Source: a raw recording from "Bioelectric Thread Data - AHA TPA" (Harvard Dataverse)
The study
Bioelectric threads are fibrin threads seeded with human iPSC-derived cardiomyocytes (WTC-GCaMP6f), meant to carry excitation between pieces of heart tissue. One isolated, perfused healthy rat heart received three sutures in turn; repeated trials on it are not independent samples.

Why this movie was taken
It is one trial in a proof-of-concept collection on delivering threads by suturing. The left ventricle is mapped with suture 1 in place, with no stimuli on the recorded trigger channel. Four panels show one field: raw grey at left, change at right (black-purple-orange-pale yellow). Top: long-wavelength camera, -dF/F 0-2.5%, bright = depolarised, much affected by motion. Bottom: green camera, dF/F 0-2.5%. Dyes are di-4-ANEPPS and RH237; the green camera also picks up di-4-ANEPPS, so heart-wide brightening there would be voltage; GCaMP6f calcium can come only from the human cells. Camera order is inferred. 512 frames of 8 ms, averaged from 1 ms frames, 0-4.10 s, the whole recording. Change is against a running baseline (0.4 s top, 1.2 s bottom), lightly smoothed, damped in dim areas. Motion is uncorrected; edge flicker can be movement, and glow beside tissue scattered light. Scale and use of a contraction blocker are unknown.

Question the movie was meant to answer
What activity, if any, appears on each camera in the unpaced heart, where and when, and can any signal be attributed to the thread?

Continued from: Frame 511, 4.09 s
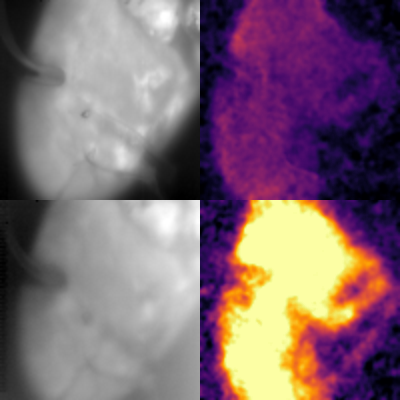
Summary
The isolated rat heart beat spontaneously and conducted from atrium to ventricle throughout. Before each of the eleven ventricular beats, tissue beyond the upper right edge, in the position of an atrium, depolarised on both cameras; the ventricle followed 34-40 ms later, as expected for AV nodal delay. Ventricular upstrokes, at 0.11, 0.51, 0.90, 1.30, 1.70, 2.10, 2.50, 2.89, 3.29, 3.69 and 4.09 s, give a cycle of 0.398 s, or 150 beats per minute, varying by only a few milliseconds. One atrial, probably sinus, pacemaker is the simplest driver; the node itself is not identified.

Whenever an upstroke was caught midway, the ventricle activated unevenly and filled in within about one 8 ms frame. Such rapid spread fits Purkinje delivery followed by gap-junction conduction. Dye signal halved in about 20 ms and lost 90% in about 60 ms. This fits the short rat action potential, shaped by early outward potassium current, although motion may distort the tail.

The heart also moved slightly. A small movement follows each beat within about 0.04-0.13 s and fits a twitch. Added to it are a displacement recurring about every 0.29 s, unrelated to the beat, and one slow shift at about 0.35-1.0 s.

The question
The movie answers this well for the heart. Both cameras show regular atrial, then wall-wide ventricular, activity; the long-wavelength response is about a fifth of the green one and looks faint away from the peak. Matching, brief, opposite-signed fluorescence changes identify this mainly as dye voltage in rat myocytes.

No signal can be attributed to the thread. Its location is uncertain; the curved strand and the pit, neither seen in recordings before suturing, are candidates. In proportion to their own brightness, the strand's notch and the pit rise and fall with the muscle, with no slow tail. The strand vibrates at about 30-35 Hz, and single-frame green spots near its tip (1.84, 1.87 and 3.84 s) fit this or noise; the green spot below the pit (about 0.6-1.1 s) follows the heart's displacement. A small calcium signal, or one synchronous with the beat, could be hidden, so thread activity is undemonstrated rather than excluded.

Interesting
1. The ventricle repeats one activation pattern: a diagonal band and a separate lower area lead, while the uppermost wall and the free border above the notch lag by several milliseconds. One recording of this heart before suturing also shows separate early areas and a late upper border, so fixed Purkinje exits explain it better than slowed conduction near the strand. I am sure of the pattern, moderately sure of the cause. Activation maps from the 1 ms frames in a matched view would test it.

2. The rhythm is steady but slow. The same heart beat every 0.28-0.31 s in two recordings before suturing, and excised rat hearts in another study averaged 4.1 beats per second [PMC3984226]. The consistent atrial lead argues against a junctional escape rhythm. Cooling, time on perfusion, dye or a contraction blocker could slow the sinus node. A temperature record, an ECG and atrial mapping over time would distinguish these.

3. The 0.29 s displacement is faster than the beat. Before suturing, the heart swung much more, at about 2.7 times per second while beating 3.2-3.6 times, so swinging independent of the beat is established there and likely here; pulsatile perfusion is the alternative. Motion tracking with pump pressure recorded, then with the pump rate changed or a contraction blocker added, would separate them.

